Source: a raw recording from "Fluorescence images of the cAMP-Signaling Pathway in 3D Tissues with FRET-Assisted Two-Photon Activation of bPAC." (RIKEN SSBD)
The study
The authors fuse the light-activated adenylyl cyclase bPAC to mTFP1, which absorbs two-photon light and passes the energy to bPAC by FRET (2pabPAC). It is designed to let cAMP production be aimed at chosen cells in 3D tissue. They use MDCK cysts and mouse liver; controls lack 2pabPAC or carry its Y72L mutant.

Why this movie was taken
It is one of several cyst trials comparing local two-photon with whole-field light. A live MDCK (dog kidney) cyst carries 2pabPAC and the PKA sensor Booster-PKA. Left: sensor brightness (grey). Right: smoothed acceptor/donor ratio (channel identity inferred) over the baseline median, blue 0.80 through cyan, green and yellow to red 1.35 or more, shaded by brightness; higher means more PKA activity. Frames are 20 s apart within runs: 1-5 baseline (0-80 s); 7-26 after local two-photon stimulation of 3 cells, per file name (175-555 s); 28-37 after whole-field one-photon light, inferred blue (602-782 s). Frames 6 and 27 are black pauses, when light was presumably given; exact times, doses and targets are unknown. Each frame averages 5 central planes 2 µm apart; 0.166 µm/pixel. Motion and bleaching are uncorrected, so the ratio may drift.

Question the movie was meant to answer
Does PKA activity change after each kind of light, and if so, when and in which cells?

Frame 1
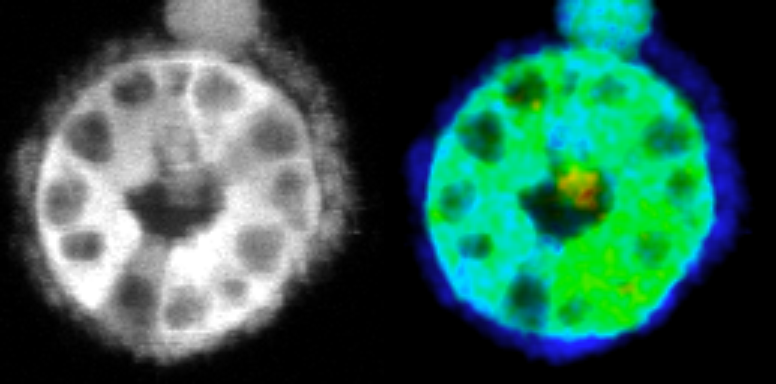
The cyst is a hollow ball of MDCK kidney epithelium, one cell layer thick. Its apical surfaces face the small central lumen and its basal surfaces face outward. In kidney epithelia, hormones such as vasopressin raise cAMP, which frees PKA's catalytic subunits to phosphorylate targets, including channels that drive fluid secretion; phosphodiesterases and phosphatases reverse this. Here light replaces the hormone: activated bPAC makes cAMP from ATP, and PKA phosphorylates Booster-PKA, raising its FRET ratio. The experiment asks whether cAMP made in three cells activates PKA only there or also in neighbours, perhaps through gap junctions, and how that compares with lighting the whole cyst.

The cells are now at baseline. Booster-PKA fills the cytoplasm and is largely excluded from the nuclei, which ring the wall as dark ovals, and its level differs between cells. Most of the wall sits close to the baseline median, so resting PKA activity looks fairly even; being a relative ratio, it does not give the absolute level. The lower-right cells read about 5-10% above most of the wall across the lumen, with a sharp step at one lateral border. This could be an expression or optical offset, or real resting PKA activity: in neurons, bPAC's activity in the dark raises the resting Booster-PKA ratio [PMC8522238]. The high-ratio patch in the lumen lies in dim material, probably shed cell matter or an apical protrusion, so I would not read it as PKA activation.

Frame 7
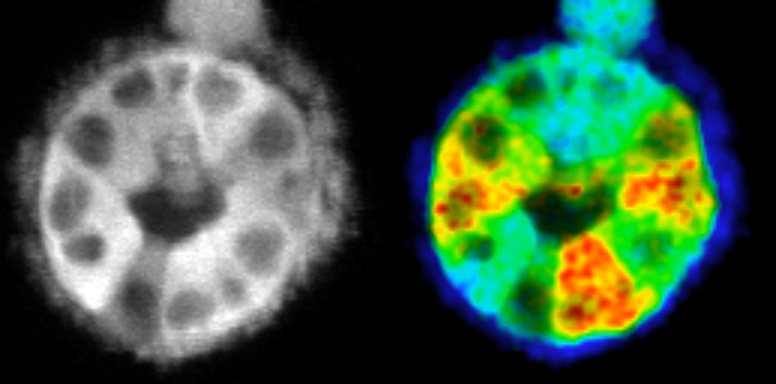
PKA has switched on in three separate sectors of the epithelium by the first frame after local two-photon stimulation, after a baseline with no sustained rise. The Booster-PKA ratio stands about 19-25% above its own baseline in the centres of these sectors, while the cells above the lumen stay at theirs. Three patches match the three intended targets, so 2pabPAC probably made cAMP there, freeing PKA catalytic subunits to phosphorylate the sensor. The rise fell within the light pause, so its onset was not captured.

The cells beside the targets respond partly. Next to the two side sectors, the ratio around adjacent nuclei is up by about 16%. The lower responder seems to end sharply at one lateral border, but much of that step was already there at baseline; the dim cell across it has risen by about 10%, half as much as the responder. Other flanking cells rise by 4-5%. Early cAMP passage through gap junctions could explain this, as could stray excitation or overlapping cells in the averaged planes.

The responders' sensor is also about 8% dimmer. Faster donor than acceptor bleaching could raise the ratio without PKA, but sister cysts lacking 2pabPAC show no such rise at this stage of the trial, although their light dose is unknown.

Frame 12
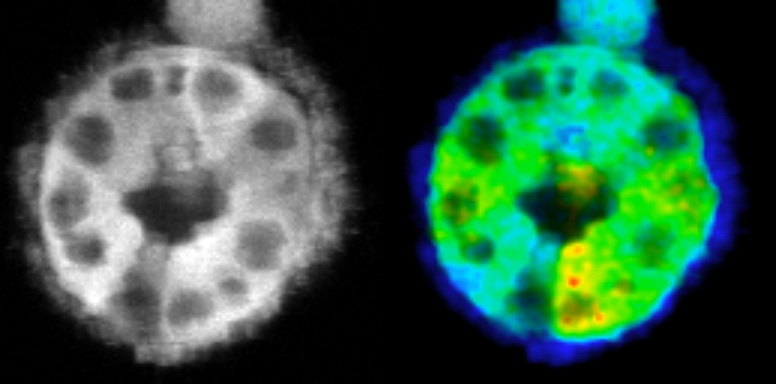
PKA activity is switching back off in all three responding sectors, so the response is transient. The Booster-PKA ratio falls progressively from about 152 s. Judged against each sector's own baseline, about half of the rise remains at 239 s: somewhat less in the right sector, more in the lower one. The lower responder looks hottest, around its nucleus and along its lateral border, largely because it started from a higher ratio; its lag behind the left sector is small.

In other work, cAMP signals after a brief flash of bPAC fall by half in about 10 s, whereas PKA activity driven by a related membrane-bound cyclase took about 10 min to return to baseline [PMC8522238]. So bPAC has probably shut off already, and the slow fall may mainly reflect PKA subunits re-associating and phosphatases stripping phosphate from the sensor, with phosphodiesterases clearing any remaining cAMP. The ratio reports the net result, so it cannot separate these steps.

The partial responses in neighbours fade as well. The cell across the sharp border crests at 130-152 s and has lost about three quarters of its rise by 239 s. No travelling wave follows; a crest one frame late in some neighbours is only a hint of limited cAMP sharing. This reversal argues against permanent donor bleaching as the main cause of the rise.

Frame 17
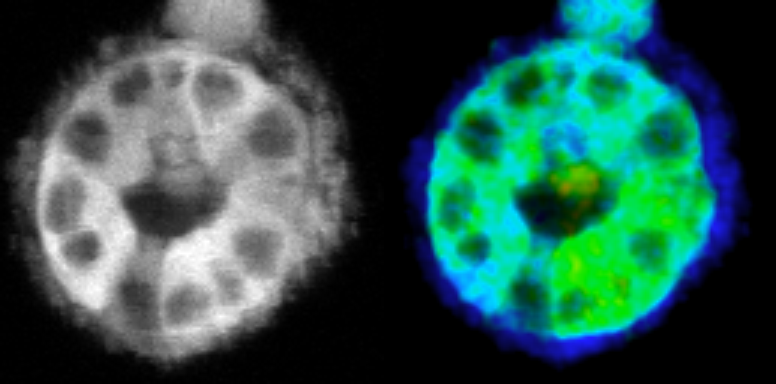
PKA signalling has now largely switched off in all three responding sectors. The Booster-PKA ratio falls most between 239 and about 282 s and more slowly afterwards; by 348 s each sector is back at about its own baseline, with at most 2-3% left once the slow downward drift of the unstimulated cells is allowed for. This slowing would fit phosphatases finishing the removal of phosphate from the sensor after cAMP has been cleared.

The sectors end close together in time. The lower and right ones still look slightly raised because those cells also read higher before any light, not because their signal persists. The lower cell again resembles the cells on its non-border side, and no new peak appears in them. The cell across the lateral border also finishes its smaller decline, giving no sign of a delayed wave of cAMP. The step that remains there matches the one at baseline, so it is a standing difference between these cells. Slight cooling elsewhere in the wall is probably bleaching drift, since sister cysts lacking 2pabPAC drift down in the same way.

The dim luminal patch stays high while the responders recover, supporting the view that it does not report their PKA activity.

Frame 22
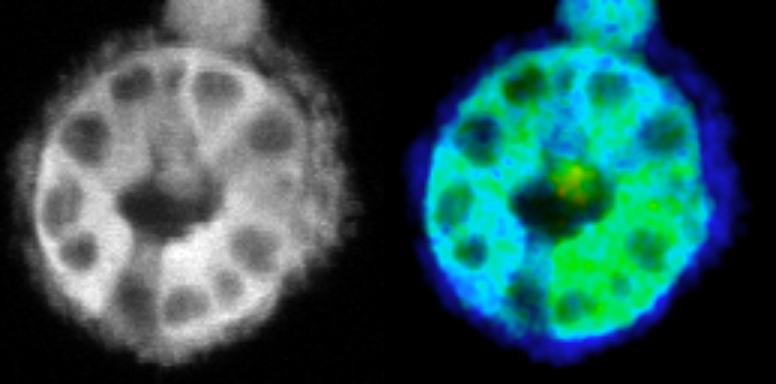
PKA activity in the lower responder has finished relaxing. The last warm Booster-PKA patches, near its nuclei, shrink by about 391 s, apart from faint flecks. From then on the cell falls only as fast as the unstimulated wall, and by 456 s it blends evenly with its neighbours on the non-border side. In this cell cAMP has probably fallen to about its resting level, and phosphatases have removed the excess phosphate from the sensor.

The step at the sharp lateral border remains, at nearly the size it had before any light. It is therefore a standing difference between cells, in resting PKA activity or in sensor and optical offset, rather than slow signal decay. The cell across the border still shows no delayed rise, so there is no sign of late cAMP spread.

The upper and left wall cools slightly too, by one to two percent, including cells that were not strong responders. Sister cysts lacking 2pabPAC drift down at a similar pace, so this is more likely bleaching than local PKA shut-off, and it accounts for the responder's late decline as well.

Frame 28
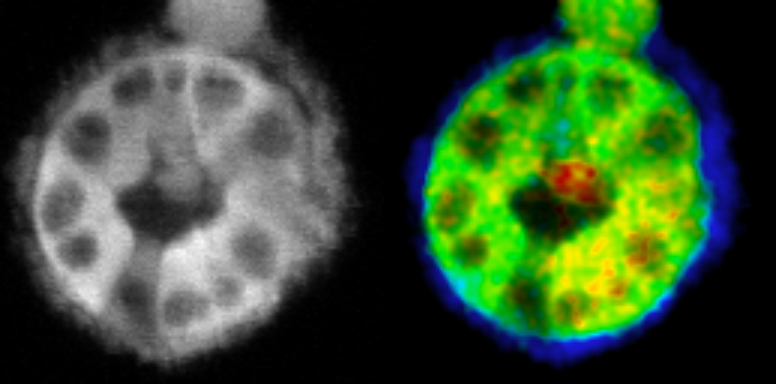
PKA has now switched on around the whole epithelium, in the first frame after whole-field light. Up to 543 s the cells only drifted slightly lower, so nothing was rising beforehand, and the onset falls within the pause. The Booster-PKA ratio climbs by about 14-23% in former responders, in the cells between them, across the sharp border and in the attached outer cell. Probably 2pabPAC throughout the cyst made cAMP almost simultaneously. The cells above the lumen, silent after local light, can therefore signal, so little cAMP reached them earlier; the cell across the border now rises about twice as much as it did then.

The lower and right cells rise again and stay highest, above a similar step at the border, which fits a standing offset plus a shared response. Their rise is no larger than after local light. The upper-left cells and the strip above the lumen rise least, perhaps from low 2pabPAC or poor signal.

The luminal patch also jumps, so it may hold responsive cell material. A purely optical shift from blue light is unlikely: in sister cysts lacking 2pabPAC the ratio moves by only 1-2% across this pause.

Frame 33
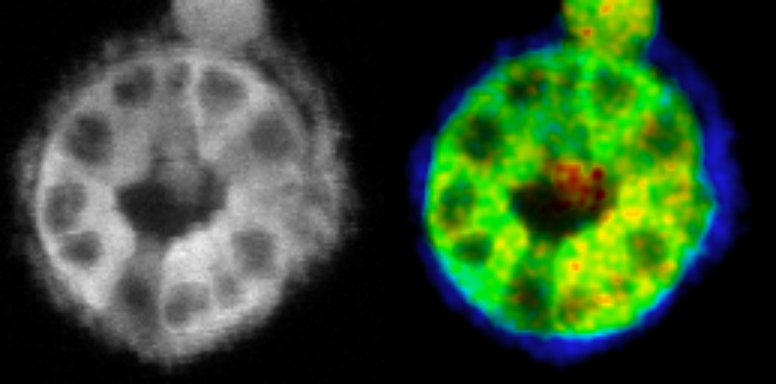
PKA activity stays raised across most of the epithelium, so the whole-field response is now a plateau with only slight early recovery. The Booster-PKA ratio changes little after about 608 s. The lower and right cells remain highest, while the upper wall and parts of the left wall ease down slightly, near the limit of the flicker. Most cells still hold about 85-95% of their rise at 695 s, whereas over a similar interval after local stimulation the three sectors had lost about half of theirs. Whole-field light produced no higher ratio in those sectors, so it probably made more cAMP than PKA needed, or kept phosphodiesterases busy for longer. With every cell producing cAMP, there would also be no unstimulated neighbours to drain it into, if gap junctions pass it. Such a plateau is not inevitable: two sister cysts carrying 2pabPAC begin to fall almost at once.

The attached outer cell behaves differently: its ratio climbs until about 630 s and then holds, perhaps because its PKA or cAMP turnover is slower. These differing courses are hard to explain by one uniform optical shift, and sister cysts lacking 2pabPAC show no comparable rise, so lasting donor bleaching contributes little. The luminal patch remains uninterpretable.

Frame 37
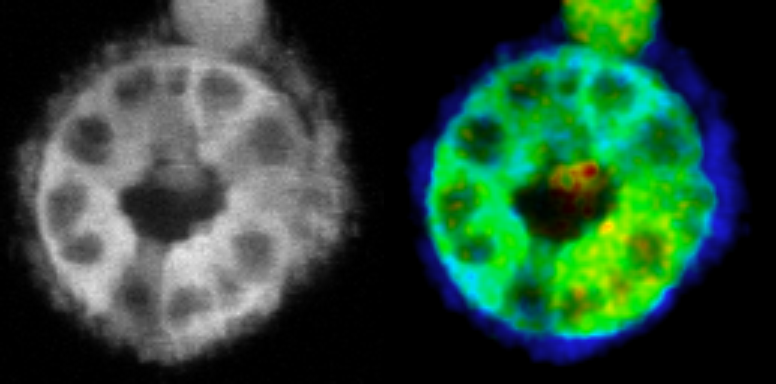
PKA is now switching off across the cyst, so the whole-field response is reversible too, ending in a delayed decline rather than a lasting plateau. The Booster-PKA ratio falls first in the upper and upper-right wall, clearly by 739 s, then along the left wall. By 782 s much of this epithelium is near the baseline median, but the resting ratio had drifted below that before the light, so recovery is incomplete: about a third to a half of the rise remains there. The lower-right cells keep about two thirds of theirs, and the outer cell, which holds longest and eases only at the end, about three quarters. Lasting donor bleaching therefore cannot explain most of the rise.

A plateau followed by a fall could mean that cAMP was dropping unseen while still high enough to keep PKA or its sensor near maximum. The gap between lower-right and upper-right cells widens, so a fixed offset alone no longer suffices; the slower cells probably made more cAMP or clear it, or dephosphorylate the sensor, more slowly. Much of the step at the lower lateral border is the old offset, and the cell across it recovers only a little faster. Such different courses around one epithelium suggest that any exchange of cAMP is too weak to equalise PKA activity.

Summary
Light stands in for hormone in this kidney epithelium. 2pabPAC makes cAMP, cAMP frees PKA, and PKA phosphorylates Booster-PKA. Phosphodiesterases and phosphatases then reverse the signal. Times are frame labels; true times after the first pause run up to about 45 s later.

PKA activity was fairly even at baseline (0-87 s), with the ratio slightly higher in the lower-right cells. By 130 s, after local two-photon light, PKA was active in three separate sectors, with ratios 19-25% above their own baselines. Cells beside them rose by about 4-16%; cells above the lumen did not respond. The signal fell from about 152 s. About half remained at 239 s, and all three sectors were back near their own baselines by about 348 s. Neighbours showed no later wave.

After whole-field light, PKA was raised around the whole wall and in the attached outer cell by 586 s, by roughly 14-23%. It held a plateau, then declined, clearly from about 739 s and first in the upper wall. At 782 s about a third to a half of the rise remained in most of the wall, and more in the lower-right cells and the outer cell. Probably cAMP clearance and sensor dephosphorylation together set these time courses.

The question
Yes, the sensor reports PKA activation after each kind of light. The 130 s frame shows a local response in three sectors, and 152-348 s shows its reversal. The 586 s frame shows a cyst-wide response, partly reversed by 782 s. Cells silent after local light respond later, so they were competent to signal.

The movie answers partly. Which sectors respond, and their recovery, are clear. Onset is hidden in both pauses, exact targets are not marked, and the partial rises beside all three responders leave stray excitation, overlapping cells or limited cAMP sharing open. Two sister cysts lacking 2pabPAC show no rise after either pause (at most 1-2%), which supports dependence on 2pabPAC, though their light doses are unknown. They drift down by about 9-12% before the second light, so slow small declines here are probably bleaching.

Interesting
1. Cells beside the targets responded partly. The cell across the lower responder's border rose by about half as much as the responder, while the upper cells did not rise at all. Limited cAMP passage could explain this, but so could stray light or overlap between planes. The rise is fairly certain; the cause is not. Repeat with one target per cyst, a cAMP sensor, and a gap-junction blocker.

2. Recovery after whole-field light was uneven. The lower-right cells kept about two thirds of their rise at 782 s and the attached outer cell about three quarters, while the upper-right wall kept about a third. After local light the lower cell recovered only slightly later than the left sector; most of its apparent lag was a higher starting ratio. High 2pabPAC or low phosphodiesterase activity could slow recovery, but few cells are sampled. Measure 2pabPAC per cell and inhibit phosphodiesterases.

3. The dark section of the lumen ends about a third larger, while the cyst's outer outline barely changes. PKA can drive fluid secretion, but a slow shift of the imaged planes or of the luminal material could look the same, the timing depends on how the edge is drawn, and two sister cysts with 2pabPAC and clear lumens show no such growth. Confidence is low. Measure lumen volume in full stacks, with forskolin and a CFTR inhibitor.

